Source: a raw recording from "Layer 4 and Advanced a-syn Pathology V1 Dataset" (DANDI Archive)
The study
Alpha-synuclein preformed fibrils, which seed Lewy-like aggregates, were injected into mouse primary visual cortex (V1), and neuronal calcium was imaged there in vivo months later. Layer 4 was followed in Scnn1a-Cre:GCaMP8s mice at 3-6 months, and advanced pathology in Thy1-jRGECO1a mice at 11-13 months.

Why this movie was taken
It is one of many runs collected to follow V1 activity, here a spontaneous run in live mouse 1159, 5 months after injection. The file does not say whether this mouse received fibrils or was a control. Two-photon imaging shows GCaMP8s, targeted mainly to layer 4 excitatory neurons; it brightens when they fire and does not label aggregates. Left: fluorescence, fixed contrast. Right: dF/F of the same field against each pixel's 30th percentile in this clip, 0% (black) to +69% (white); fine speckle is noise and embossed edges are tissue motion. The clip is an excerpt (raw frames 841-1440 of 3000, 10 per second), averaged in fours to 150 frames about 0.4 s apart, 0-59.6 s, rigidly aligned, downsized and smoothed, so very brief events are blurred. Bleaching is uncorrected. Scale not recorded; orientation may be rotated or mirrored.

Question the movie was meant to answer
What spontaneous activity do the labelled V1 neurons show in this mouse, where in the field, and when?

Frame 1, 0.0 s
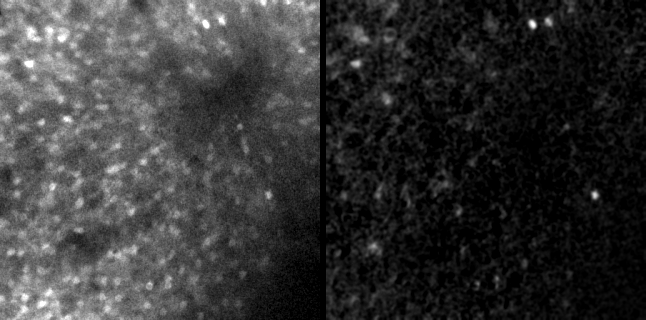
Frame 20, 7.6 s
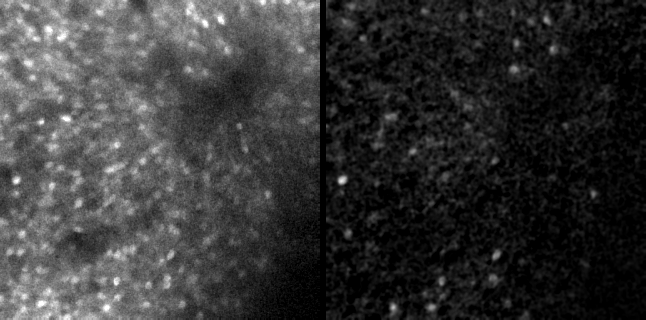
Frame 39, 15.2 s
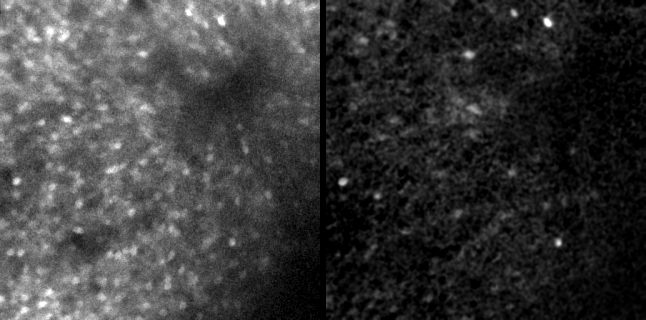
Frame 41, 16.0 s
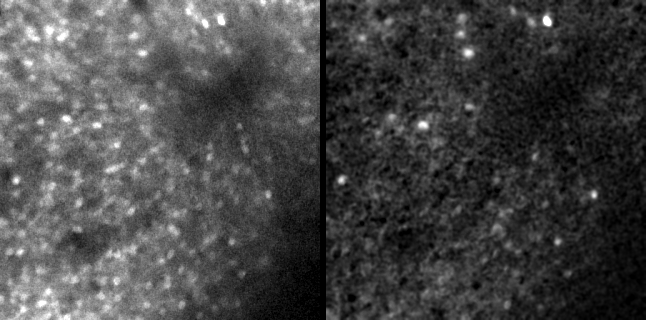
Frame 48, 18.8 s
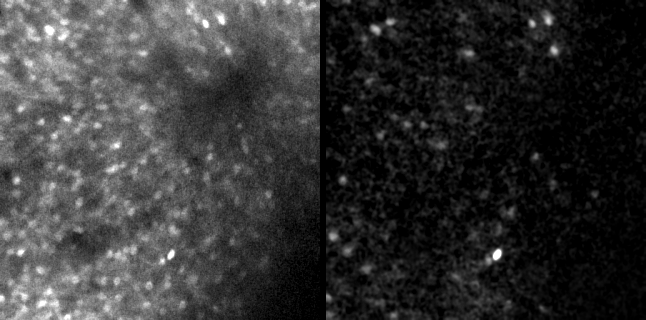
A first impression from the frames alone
Nearly the same scattered set of neurons is active at 0-5 s and again at 16-19 s. The pair and the isolated margin cell are raised at 0-1.6 s, and an upper-corner soma is visible at 3.2-4.8 s. After an interval when only some are active, both pair members, the margin cell and the upper-corner soma are raised again at 16.0-18.8 s. The notes treat the margin-side cell at 16 s as another neuron, but its position matches the first one. Recurrence of distant cells with silent neighbours between them resembles spontaneous ensemble reactivation, which is described in V1 from other work. Two occurrences could be chance, and the second coincides with a suspected focus slip.

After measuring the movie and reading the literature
Four neurons brighten twice; ensemble not shown
Four of 185 active spots in one mouse's visual cortex were bright in the first seconds and again at about 16-19 seconds, but most others active at those times differed, and two events cannot tell a small ensemble from coincidence or tissue movement.

Three tests that the ensemble reading needs could not be run: the full 3000-frame recording, a true z-position estimate and a behaviour record were not available. The one held-out test, a grating run of the same field, went against it.

What is seen: four of four named cells are bright at both times. The margin cell at 16 s is the one seen at 0 s. Near 16 s the four reach half-rise between 15.2 and 16.4 s, with neighbouring cells flat on average. The processing could blur these steps but is unlikely to make them in four separated cells.

What fails is the wider description. Of 185 active ROIs, 33 were on in the first window and 54 in the second; 8 were shared, about what chance gives. Strict thresholds give a marginal excess (p 0.04-0.05). Recurrence is clean in two of four: the right pair member stays on between the windows and the margin cell is off only briefly. The overlap test would usually reveal an ensemble of 8-12 cells, but a four-cell one only a quarter of the time, so it rejects 'nearly the same set' and leaves a small ensemble open.

The four cells do fluctuate together more than slow trend explains. Their mean correlation of 0.57 stays at 0.35-0.49 after detrending or high-pass filtering, beyond shifted data and more than 99% of random four-cell sets. They were, however, chosen because they coincide. Most of the correlation goes when a focus proxy from inactive tissue is regressed: 0.19, or 0.16 with neuropil, against 0.47 with the proxy and neuropil shifted in time. A residue stays significant (p = 0.0065 with the proxy alone) and reaches p = 0.06 with all regressors after high-pass. The proxy may include real background activity, so this does not prove motion. Direct comparison also fails to show the same tissue state at 0-5 and 16-19 s, which speaks against one shared focal plane as the whole cause.

In the grating run the four were never active together, though three were in one frame, and correlation was at chance. Stimulation makes this a weak test.

Recurring spontaneous ensembles in layer 2/3 of mouse visual cortex are established (PMC8376248), as is axial motion as a hazard (PMC7318612). The dataset record reports nothing on this and its paper was not found. Treatment is unknown, so nothing can be said about alpha-synuclein. My commitment, at 55%, is a selected coincidence of a few strongly active cells with a tissue-state contribution; a real small ensemble, at 15%, is not excluded.

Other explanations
1) Genuine small ensemble, about 15%. For: the AGAINST list above; three of the four have half-rises within 0.4 s. Against: two events, 2 of 4 cells cleanly off between, the correlation shrinks with the focus proxy, 0 of 1 repeat. The set-overlap test does not exclude it: an implanted 4-cell ensemble is detected in only 25% of trials, 8 cells in 80%, 12 in 95%. A large ensemble is thus unlikely; a four-cell one is untested by it.
2) Focus slip as main cause, about 15%. For: PCs specifically remove most of the correlation; template correlation falls to 0.916 at 18.0 s. Against: flat neighbours for the steps; rises at 15.2-16.4 s precede that minimum; masked structure at 0-4.8 and 16-18.8 s barely matches (r 0.011; 0.087 and 0.148 within windows).
3) Shared arousal or running state, about 15%. For: 42-52 ROIs active at 16-18.4 s, with neuropil rise. Against: removing mean neuropil or population mean does not lower the four-cell r; it would not alone pick these cells. Behaviour not recorded in the files seen, so untested.

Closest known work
Nearest, opened in passages: PMC8376248. Same: recurring spontaneous coactive neurons in mouse visual cortex, tested with circular-shift surrogates. Differs: layer 2/3, whole sessions over weeks, ensembles significant; here four cells targeted mainly to layer 4, two events, cause unresolved. What would be left as new is only a layer 4 case, and it is not established.
PMC8643497 (passages): fibril-seeded mice, layer 2/3 somatosensory cortex; spontaneous activity raised, pairwise correlation unchanged when stationary, raised during whisking. Differs in area, layer and injection site; our mouse's treatment is unknown.
PMC7318612 (passages): axial motion in awake V1 alters apparent signals and their correlation with running, chiefly for synapses; somata are less affected. A known hazard, not the same observation.
PMC4338011 (not opened): spontaneous ensemble patterns in V1 under anaesthesia.

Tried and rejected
Slow shared trend or bleaching as sufficient cause: rejected. Correlation survives detrending and high-pass; neuropil falls only from 265.3 (0-20 s) to 255.6 (40-60 s), and 63% of ROIs are higher early.
Removing one event: r 0.57 with frames 1-13 out, 0.50 with frames 40-52 out, 0.34 in frames 1-50, 0.16 after frame 55 when the cells are mostly quiet.
Same-spacing windows: 62 of 102 starts overlap as much or more.
Positive control: 17-19 s vs 27-28.4 s share 21 ROIs vs 8.8 expected (hypergeometric 8e-7), and masked tissue also matches (r 0.07). These windows were picked from the similarity matrix, so p is optimistic; background could carry activity, so focus is likely there but not proven.
Other movies: 0-11% of block pairs have nominal p <0.01 (6% here), so hypergeometric p values are inflated by slow activity. Same windows in five movies: 4-10 shared cells, circular p 0.03-0.94; the 0.03 is the grating run (4 shared, 5.6 expected from set sizes).
Matched cells: pairwise r here barely predicts r in the grating run (0.10, 149 cells).
PROCESSING: rigid alignment, resizing and smoothing cannot create separate steps in four distant cells, and I measured the left panel, but the left panel is itself smoothed, averaged in fours (blurs onset order) and 8-bit (clips the brightest pixels). The right panel's in-clip 30th percentile makes early activity look raised relative to later; my traces use the same in-clip percentile. The excerpt starts with three cells already on, so the first event's onset is unseen. Single-plane imaging cannot separate z-motion from activity fully. ROIs are automatic and may split cells; PCs may remove true activity.

